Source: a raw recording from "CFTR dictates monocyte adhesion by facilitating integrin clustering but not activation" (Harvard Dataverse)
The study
The authors ask what role the chloride channel CFTR, mutated in cystic fibrosis, plays in monocyte adhesion and integrin behaviour. Flow-chamber recordings were made on three days, with or without the chemokine CCL2 and with 0, 10 or 50 uM CFTR inhibitor.

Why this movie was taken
It is one field of many in the adhesion assay, not chosen for what it shows. Condition: CCL2 plus 10 uM CFTR inhibitor (compound and timing not recorded); no addition during filming is recorded. The monocytes' source is not recorded for this assay. The paper describes a chamber coated with P-selectin and ICAM-1. Single-panel greyscale transmitted light with DIC-like relief; nothing is fluorescently labelled, so integrins cannot be seen. Dark bands at top and bottom appear to be channel walls. Flow is given as right to left (inferred, not recorded); shear stress and time since perfusion began are unknown. 512 x 512 px, about 0.97 um per pixel (inferred); 30 raw frames, 0.1 s apart (inferred), 0 to 2.9 s; fixed contrast, no registration or shading correction. 'Adherence' names the assay, not each cell's behaviour. Cell density differs between fields.

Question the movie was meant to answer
Under flow, which monocytes stay in place and which move over these 3 s, and how?

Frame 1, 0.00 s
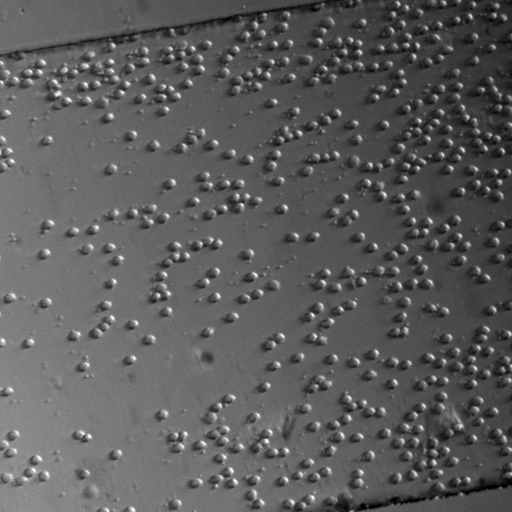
Monocytes in this chamber face the choice they face in an inflamed venule: be carried off by flow or hold to the wall. In vessels, selectin bonds form and break fast enough to let a cell roll; chemokine signalling through CCR2, the receptor for CCL2, then shifts integrins such as LFA-1 and VLA-4 toward high affinity, and the cell arrests. Here the coating offers P-selectin, bound by PSGL-1, and ICAM-1, bound by LFA-1 and Mac-1, so VLA-4 has no coated ligand. With CCL2 present and CFTR inhibited, the test is whether cells hold, roll or detach; without the other conditions, this field cannot isolate CFTR's contribution.

Several hundred monocytes already lie at the surface, most in similar focus, so the population has settled near the substrate. They are nearly round, about 10 µm across, with no obvious flattening or lamellipodia, so they have not visibly begun the spreading that can follow firm arrest. They are denser toward the presumed upstream side and near the walls, and many sit in short chains or clusters, perhaps because attached cells capture passing ones or slow the flow locally, though uneven loading would also do this. A still image cannot separate arrested from slowly rolling cells; displacement will.

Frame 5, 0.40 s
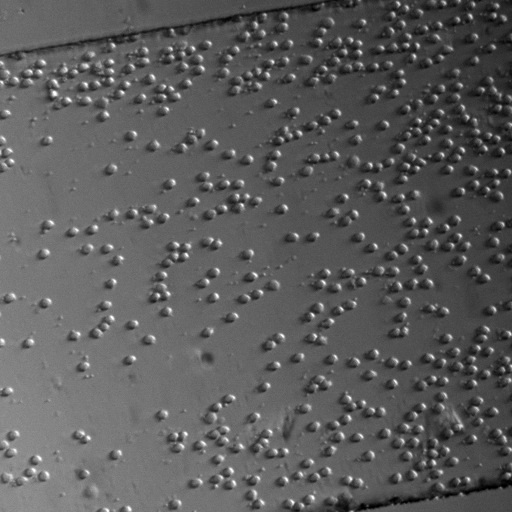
Most monocytes resist the flow over this interval, keeping both their positions and their rounded form. A firm hold needs enough bonds to share the drag, probably LFA-1 or Mac-1 on ICAM-1, but 0.4 s is too short to distinguish lasting arrest from a pause between rolling steps.

A few cells move, mostly downstream, in three ways. One isolated cell below the upper wall creeps about 5 µm, and another in the sparse midfield about 2 µm, roughly 5 to 13 µm/s, consistent with rolling as rear bonds break and new ones form ahead. By contrast, a cell in a mid-channel chain stays put until 0.2 s, blurs with motion at 0.3 s, and by 0.4 s lies about one cell diameter downstream, beside a cluster. Its load-bearing bonds probably failed abruptly; fresh wall bonds, PSGL-1/L-selectin contact or simple blockage by its neighbours could explain the stop. In a doublet near the lower wall, one cell swings about 10 µm around its nearly stationary partner between 0.2 and 0.4 s, ending on the downstream side; cell-cell contact or a remaining wall tether may act as the pivot, though flow bending around the partner could carry it the same way. These displacements support the inferred flow direction.

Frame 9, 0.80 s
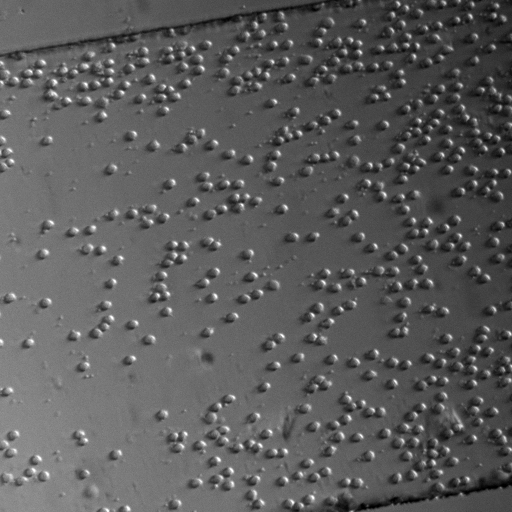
The immobile majority is now more consistent with arrest than with brief pauses: at the pace of this interval's faster creeper, a cell would travel about one diameter in 0.8 s, yet most have not visibly shifted. Bonds that reform as fast as they break could still hold them.

The few movers slip downstream without being swept away. In the sparse midfield, one monocyte approaches a stationary neighbour by about 6 µm in shrinking steps, roughly 15 µm/s on average; fresh bonds or the neighbour's disturbance of the flow could slow it. In a lower cluster, another hops about 10 µm between 0.4 and 0.6 s, then stops among other cells, again suggesting abrupt bond failure followed by recapture or blockage. Toward the lower downstream side, one member of a doublet swings around its nearly stationary partner, as if cell-cell contact or a remaining wall tether acts as a pivot.

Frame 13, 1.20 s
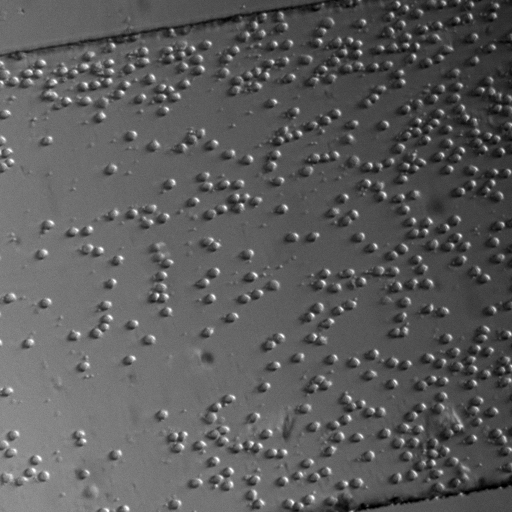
Most monocytes keep holding, but a tight group of about five in the mid-channel loosens and then gives way together. One upstream cell slides about 3 µm and others creep 1 to 2 µm by 1.0 s; the group blurs at 1.1 s, and by 1.2 s three cells remain, one near its original site and two about one diameter or more downstream, still smeared. The other two are swept away: faint streaks run downstream from the group at 1.1 and 1.2 s, the first about 140 µm long within one frame, so a freed cell travels at over 1 mm/s. Such cooperative failure makes sense if cells lean on or stick to one another: losing one anchor shifts drag onto its neighbours' remaining bonds. No passing cell is visible upstream, so a collision is a less likely trigger. Clustering therefore does not guarantee a firmer hold.

Two other monocytes let go and meet neighbours. One near the lower wall skims about 30 µm downstream at roughly 100 µm/s and by 1.2 s reaches a short row, whose upstream cell smears too. One at the upstream edge near the upper wall pales at 1.1 s, then streaks about 80 µm to a cluster by 1.2 s. In a trio below the upper wall, the upstream cell moves about 10 µm into its neighbour's place as that neighbour shifts about 9 µm, as if pushed. An isolated cell rests, then advances about 6 µm, suggesting intermittent tethering.

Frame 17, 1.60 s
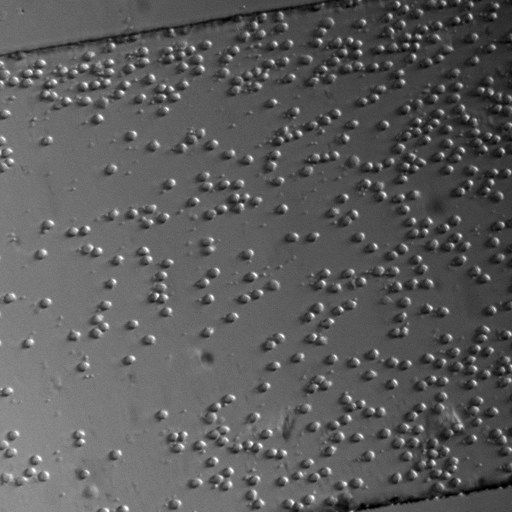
Two monocytes dislodged from the mid-channel cluster regain their hold. They slip another 12 to 13 µm downstream together, almost all by 1.4 s, then sharpen and creep only about 2 µm more. They stop touching each other, with no cell immediately downstream to block them, so fresh wall bonds probably caught the pair: P-selectin could brake it, with ICAM-1 binding adding strength. The cell left at the original site stays put, so its own anchorage outlasted the group's failure.

Two monocytes that had been carried along the wall are also caught, both beside anchored cells. The one that flew about 80 µm near the upper wall is sharp within a cluster by 1.3 s; the one that skimmed the lower wall is sharp against a stationary cell by 1.4 s, while a cell of the row it met swings to its partner's downstream side. Contact or blockage by attached neighbours could have stopped them, aided by new wall bonds.

Other holds fail abruptly. In a downstream stack, one monocyte blurs at 1.5 s and lies about 9 µm downstream by 1.6 s, while the two cells beneath it stay. In a midfield doublet, one partner swings downstream around the other, mostly after 1.5 s, again suggesting a pivot. The monocyte first seen closing on its stationary neighbour advances only about 1 µm. Most other cells remain in place, strengthening the case for arrest.

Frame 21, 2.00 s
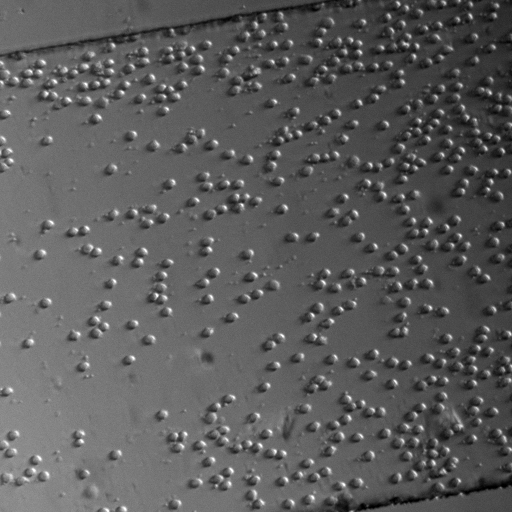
Crowding now seems to redirect a monocyte rather than simply shelter it. Below the upper wall, at least one cell in a loose cluster loses its place around 1.7 to 1.8 s and slides about one diameter downstream into its neighbours, leaving a compact, overlapping clump that persists to 2.0 s. The overlap suggests that it has been pushed against or partly over cells still anchored to the wall, so contact, perhaps through PSGL-1 and L-selectin, may be holding it as much as wall-bound integrins. Farther upstream, the monocyte caught in a cluster at 1.3 s lets go again at about 1.8 s and comes to overlap other cells, so its hold was brief.

The pair recaptured from the mid-channel cluster is not firmly arrested either: its lower cell blurs at 1.8 s and swings about 9 µm downstream, while its partner shifts only about 2 µm, another probable pivot. A few other monocytes creep 2 to 5 µm, consistent with gradual bond turnover. Near the lower wall, one cell of a short row dims at 1.9 s and is gone by 2.0 s, probably detached, although it sat close enough to the edge of view to have slipped out of sight. The great majority still hold, and remain round rather than spread.

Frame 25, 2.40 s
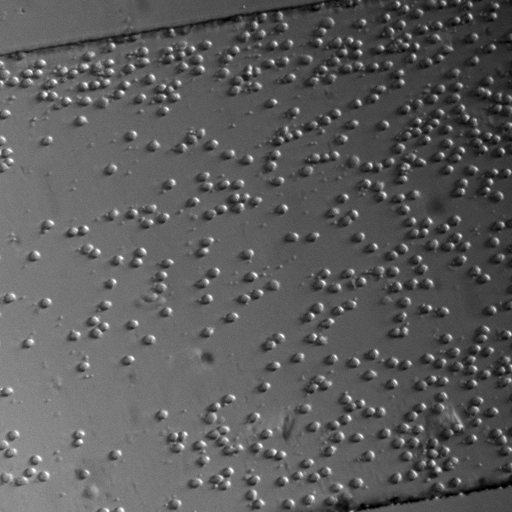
Two neighbouring monocytes at the bottom of a sparse-midfield stack lose their hold together. Both are steady and sharp until 2.3 s, then smear at 2.4 s, while the cells just above and below stay. Failure confined to the touching pair fits shared load, with one cell's broken bonds passing drag to the other, although a collision could also do it. Whether they are recaptured is not yet visible.

Single cells move in three styles. Near the lower cluster, one creeps about 6 µm at a fairly even pace, as expected when bonds turn over continuously. A downstream midfield cell instead rests, steps about 5 µm between 2.1 and 2.3 s, and rests again. The isolated cell below the upper wall, which had been creeping at a few µm/s, blurs at 2.3 s and by 2.4 s lies about 14 µm farther on: this is an abrupt slip rather than steady rolling, and it is sharp again with no cell in front of it, so wall bonds probably caught it.

Two cells of a lower row slip about 8 µm into neighbours and have settled by 2.4 s. In the upper clump one cell has separated, but the others still overlap. Most monocytes still hold.

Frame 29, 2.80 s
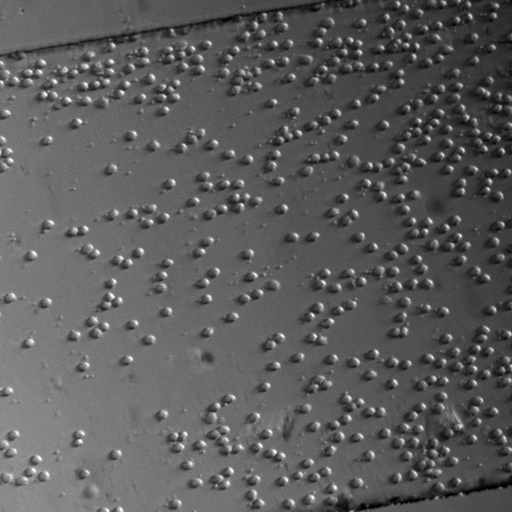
The pair that broke loose regains its hold, loses it, then stops against an anchored monocyte. Still touching, the two cells slow from 2.5 s and look sharp at 2.6 s with no cell immediately ahead, so new wall bonds, perhaps P-selectin with PSGL-1, probably braked them. They then jump about 20 µm around 2.7 s and by 2.8 s form a triplet with the stationary cell. That cell barely moves, suggesting firm anchorage; contact or blockage may now hold the pair. Their joint travel strengthens the case for mechanical coupling.

The lower cell of the pair recaptured earlier from the mid-channel cluster creeps, then steps away from its partner toward a downstream neighbour, about 10 µm altogether. Such an exchange suggests cell-cell contacts are also brief. The steady creeper near the lower cluster blurs at 2.7 s and is sharp again about 16 µm downstream by 2.8 s, so one monocyte can switch from even rolling to slip and recapture within a second. The cell caught beside the lower wall at 1.4 s also slips on, by about 10 µm, and in the upper clump the overlapped cells separate.

Most monocytes remain round and in place, but this field alone cannot tell whether CFTR inhibition altered that balance.

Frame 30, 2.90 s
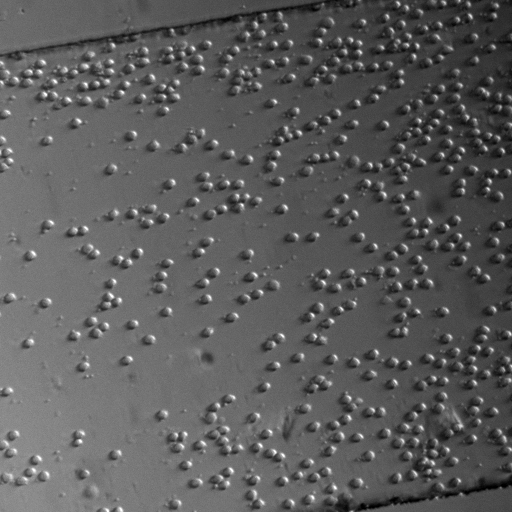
Another monocyte gives up its place abruptly and is caught almost at once. In the right mid-channel, a cell jumps about 10 µm downstream within 0.1 s, roughly 100 µm/s, and already looks sharp beside a stationary column. Continuous slow rolling cannot explain that step. A loss of load-bearing bonds followed by fresh wall bonds, cell-cell contact or blockage probably can, but its hold there is untested.

In a small lower cluster, the upstream monocyte pales and smears after shifting only about 2 µm toward its neighbours, the look other cells here had as they let go; whether it leaves or is held lies beyond the film. Most other shifts are about 1 µm, too small to interpret alone, and the triplet formed by 2.8 s stays together.

Across these 3 s, about nine in ten tracked monocytes stay within 1 µm of their place without visible spreading, while a minority creep, pivot or slip and are often recaptured. That fits varied bond strength, but neither integrin state nor CFTR's effect can be read from this field.

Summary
Monocytes resist drag by sharing it among bonds to the wall: PSGL-1 binds P-selectin in fast, brief contacts, and activated LFA-1 or Mac-1 binds ICAM-1 more firmly. That scheme comes from other work; this movie shows only the resulting motion. About nine in ten tracked monocytes stay within 1 µm of their place, and round, from 0 to 2.9 s. A minority move downstream by creeping, pausing and stepping, pivoting around neighbours or slipping abruptly.

A mid-channel cluster of about five loosens and breaks up at 1.1 s: two cells are swept away at over 1 mm/s, leaving faint streaks, two regain a hold by 1.6 s and one stays. One recaptured cell slips again at 1.8 and 2.7 s. A cell freed near the upper wall at 1.1 s flies about 80 µm, is caught in a cluster by 1.3 s and lets go again at 1.8 s. From 2.4 s a touching pair breaks loose, halts at 2.6 s, then jumps to an anchored cell by 2.8 s. At 2.9 s another monocyte jumps about 10 µm within one frame. Losing a hold therefore often leads to recapture rather than escape, probably through new wall bonds, cell-cell contact or blockage, but the new hold is often short-lived.

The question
Partly answered. The great majority stay, in both dense and sparse areas, and touching cells move at least as often as isolated ones. One isolated monocyte below the upper wall moves about 30 µm in total: mostly a creep of a few µm/s, consistent with rolling, plus one slip of about 14 µm at 2.2 to 2.4 s. Pivoting shows by 0.4, 0.8 and 1.6 s; abrupt slips show throughout, from 0.3 s. Three seconds cannot separate lasting arrest from long pauses, and a cell's spin is not resolved, so rolling and sliding remain hard to distinguish. Integrin state, bond type and CFTR's effect cannot be read from this field. Fields also vary widely: about two thirds of cells stay within 3 µm in another field of this condition, and under half in one CCL2 field without inhibitor, but density, position and time are not matched.

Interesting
Monocytes can circle anchored neighbours. In a mid-channel doublet, one passes from the upstream to the downstream side of its nearly stationary partner between 0.8 and 2.9 s. I am confident of the motion, but only moderately of adhesive contact, because flow around an obstacle could do the same. Blocking PSGL-1 or L-selectin, with beads as a control, would test this.

Touching monocytes can fail and travel together, as the pair does at 2.4 to 2.8 s. Shared load is plausible; confidence is moderate. Contact can also dislodge: near the lower wall, an arriving cell reaches a row at 1.2 s and a row cell swings downstream. Faster imaging and comparison of detachment in pairs and matched single cells at several shear stresses would help.

Mobility seems persistent: the isolated monocyte keeps advancing, and several recaptured cells slip again, while most others hold throughout. This could reflect cell-to-cell differences in integrin activation or clustering, or patchy coating; confidence is low. Other work reports that CFTR-deficient monocytes cluster integrins poorly while activating them normally [PMC13685610]. Longer tracking with activation and clustering readouts and coating maps, across inhibitor doses and CCL2 conditions, could separate these.

